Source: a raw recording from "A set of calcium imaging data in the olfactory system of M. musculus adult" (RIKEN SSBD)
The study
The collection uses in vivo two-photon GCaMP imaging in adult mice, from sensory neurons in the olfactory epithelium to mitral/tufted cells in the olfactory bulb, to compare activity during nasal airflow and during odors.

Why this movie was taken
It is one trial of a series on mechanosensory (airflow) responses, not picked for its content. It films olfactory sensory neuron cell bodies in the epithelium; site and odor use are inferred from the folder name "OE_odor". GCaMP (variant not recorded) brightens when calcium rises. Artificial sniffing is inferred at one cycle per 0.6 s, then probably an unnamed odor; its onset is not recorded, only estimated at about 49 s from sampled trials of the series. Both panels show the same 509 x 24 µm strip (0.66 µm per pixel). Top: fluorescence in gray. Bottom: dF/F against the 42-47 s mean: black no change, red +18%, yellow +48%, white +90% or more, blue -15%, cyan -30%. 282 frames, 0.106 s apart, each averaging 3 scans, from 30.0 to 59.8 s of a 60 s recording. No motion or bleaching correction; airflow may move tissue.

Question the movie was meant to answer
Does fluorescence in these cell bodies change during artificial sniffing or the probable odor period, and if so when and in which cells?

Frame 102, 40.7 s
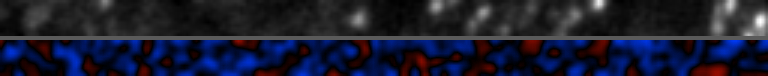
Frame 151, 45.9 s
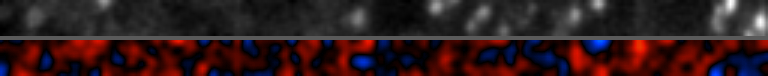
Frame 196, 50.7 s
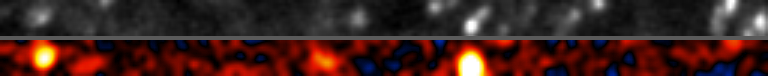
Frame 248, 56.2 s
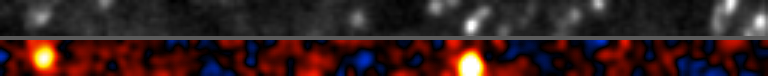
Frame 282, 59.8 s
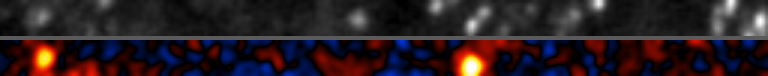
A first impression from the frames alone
Staggered recruitment of a few sensory neurons that does not travel along the epithelium. Seen: from about 48.4-48.5 s the cluster neuron rises first. The sparse-end neuron follows at about 48.8 s, and the two weak sources become evident from about 48.8 to 50.4 s, while most somata stay at rest. The two strong responders lie roughly 280 µm apart. Sources between them or beside the second start later, so the order does not follow position as an advancing airflow or odor front would predict. The 0.3-0.4 s lag between the two is shorter than one inferred 0.6 s sniff. Known: a mature neuron typically expresses one receptor type, and cAMP transduction reaches threshold sooner when the drive is stronger. Inference: each neuron crosses threshold at a different point as odor concentration ramps up. The notes report the same first responder in three sister trials, so the cause is a timed stimulus, though an airflow change is not excluded.

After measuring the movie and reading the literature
Most apparent staggering is slow or dim signals
A few smell-sensing cells in one mouse nose seem to switch on one after another, but much of that order arises because dim or slow signals take longer to rise out of the noise; a true delay of roughly a tenth of a second for one cell remains possible.

What these data cannot test comes first: there is no odor valve trace, airflow trace, concentration series or clean-air trial, so the cause of the response and of any timing difference is untested.

In one strip of olfactory epithelium, four sources brighten near 48.4 s in 4 of 4 trials, while six of seven other somata measured change by 0.08 or less. Two sources are clear somata; the others may be out-of-focus tissue. The cluster cell crosses a fixed threshold first in 4 of 4 trials, and the sparse-end neuron 0.2-0.4 s later.

Much of this order comes from the threshold. Shrinking the cluster cell's own trace to the peak size of the dim tissue, with measured noise added, predicts its late detection in 4 of 4 trials; for the patch this works in 3 of 4. These two give no firm evidence of a separate start, although the patch fits about 0.2 s late with a calibrated error near 0.08 s.

The sparse-end neuron is different: size alone fails in 3 of 4 trials. It rises more slowly, reaching half its peak at about 1.6 s against 0.8 s, and over 2.0-2.5 s a slowed response beats a delayed one in 4 of 4 trials; over 1.5 s this holds in only 1 of 4, with near ties. Evidence about its start conflicts. Template-free fits put it on average 0.04-0.22 s after the cluster cell, early linear fits agree in direction in 4 of 4 trials, but exponential fits give -0.02 to 0.07 s. A real lag of about one frame is thus possible, smaller than the detection gap. Receptor drive, calcium handling or sensor nonlinearity could each cause it.

The reader's ramp mechanism is therefore possible for one cell pair, unnecessary for the dim tissue, and untested throughout. The argument against a travelling front is uninformative: a front faster than about 2.6 mm/s would cross the 281 um within a frame. A timed stimulus is supported by repetition in the same cells.

Averaging three scans per frame and display smoothing blur the foot of each rise and limit timing to about a frame; they cannot create the responses.

The nearest paper opened, PMC7335155, reports highly diverse, trial-stable kinetics among sensory neuron somata; PMC9354957 reports cell-to-cell latency differences, and PMC6597857 latency differences among sensory inputs during artificial inhalation. The probable source paper, Iwata et al. 2017, could not be read. What remains is a caution: recruitment order should be corrected for response size and rise speed before being read as a time code.

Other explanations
1. Sequential threshold crossing during an odor ramp (the reader's mechanism): a true S2 lag near 0.1 s, positive in 4 of 4 trials in most early fits, is compatible; S3 needs none. The necessary test, a concentration series with valve and airflow traces, cannot be run here. About 20%.
2. Advancing odor or airflow front: a front faster than about 2.6 mm/s crosses 281 um in one 0.106 s frame (arithmetic), so the order neither supports nor excludes a front. S1 and S2 differ in rise shape, which a front does not explain. About 5%.
3. Airflow change rather than odor, compatible with either timing account: needs a clean-air switch, not available. Sniff-frequency signal near 1.67 Hz is present in the whole field without clear, repeatable drive of these sources before 48 s; one exception is S1 in trial 25, whose largest pre-stimulus peak is at 1.68 Hz, amplitude 0.019. About 10%.
4. Motion, focus or display artefact as the cause of the brightening: shifts SD about 0.03 native pixel, saturation about 0.01%. Under 2%. S3 and S4 may be out-of-focus tissue, so they are not counted as identified neurons.

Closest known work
PMC7335155 (opened), nearest: in vivo imaging of mouse OSN somata; calcium response kinetics in one field are highly diverse and each cell's waveform is remarkably stable across trials of one odor when respiration is stabilized. Same: diverse, repeatable somatic kinetics. Differs: freely breathing, known odors; the passages I read do not separate onset from rise speed.
PMC9354957 (opened): 410 odor-modulated OSNs in one field; waveform and response latency vary from cell to cell. Same kind of result, many more cells; its caption sorts by time to peak.
PMC6597857 (opened): artificial inhalation at 0.25 Hz; OSN-input latencies 197-321 ms (25th-75th percentile), specific to glomerulus and odorant, by a 4-SD threshold. Differs: axon terminals.
PMC6397951 (search result only): glomerulus-specific onset latencies in juxtaglomerular cells.
PMC5684307 (search result only): primacy code from earliest-activated receptors.
Left as new: only the within-strip test that amplitude and rise speed inflate threshold order; no new biological phenomenon.

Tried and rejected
Motion, saturation and duplicate frames: rejected as causes. My first draft's claim that all sources start together: narrowed, because template-free fits put S2 after S1. My first draft's claim that slowing beats delay for S2: true over 2.0-2.5 s, but only 1 of 4 trials at 1.5 s; for S3 1 of 4 and S4 0-2 of 4, so no slowing is claimed for them. Pure-shift fit over 0.8 s: S2 0.14-0.36 s, S3 and S4 unstable. Delay-plus-slowing fits returned negative delays, sometimes at the -0.3 s grid edge, and an injected slowing returned d 0.1; not used to exclude a lag. Sniff-locked steps in the rise: inconsistent; S1 exceeds neighbouring frequencies in 3 of 4 trials, most in trial 25, with unlike phases, S2 mostly not. Post-onset S2 has its spectral peak near 1.7 Hz in 2 of 4 trials; not pursued. Fifth edge source: too noisy.
PROCESSING: traces come from the gray panel, 8-bit, gamma-inverted, lightly smoothed, with an unknown display floor, so dF/F sizes are not absolute; each frame averages three scans (0.106 s), which quantizes detection times and makes lags near 0.1 s one frame long. This cannot create the brightening. It cannot by itself create a source-specific lag, since all sources share frames, but averaging and smoothing blur the foot of a rise.

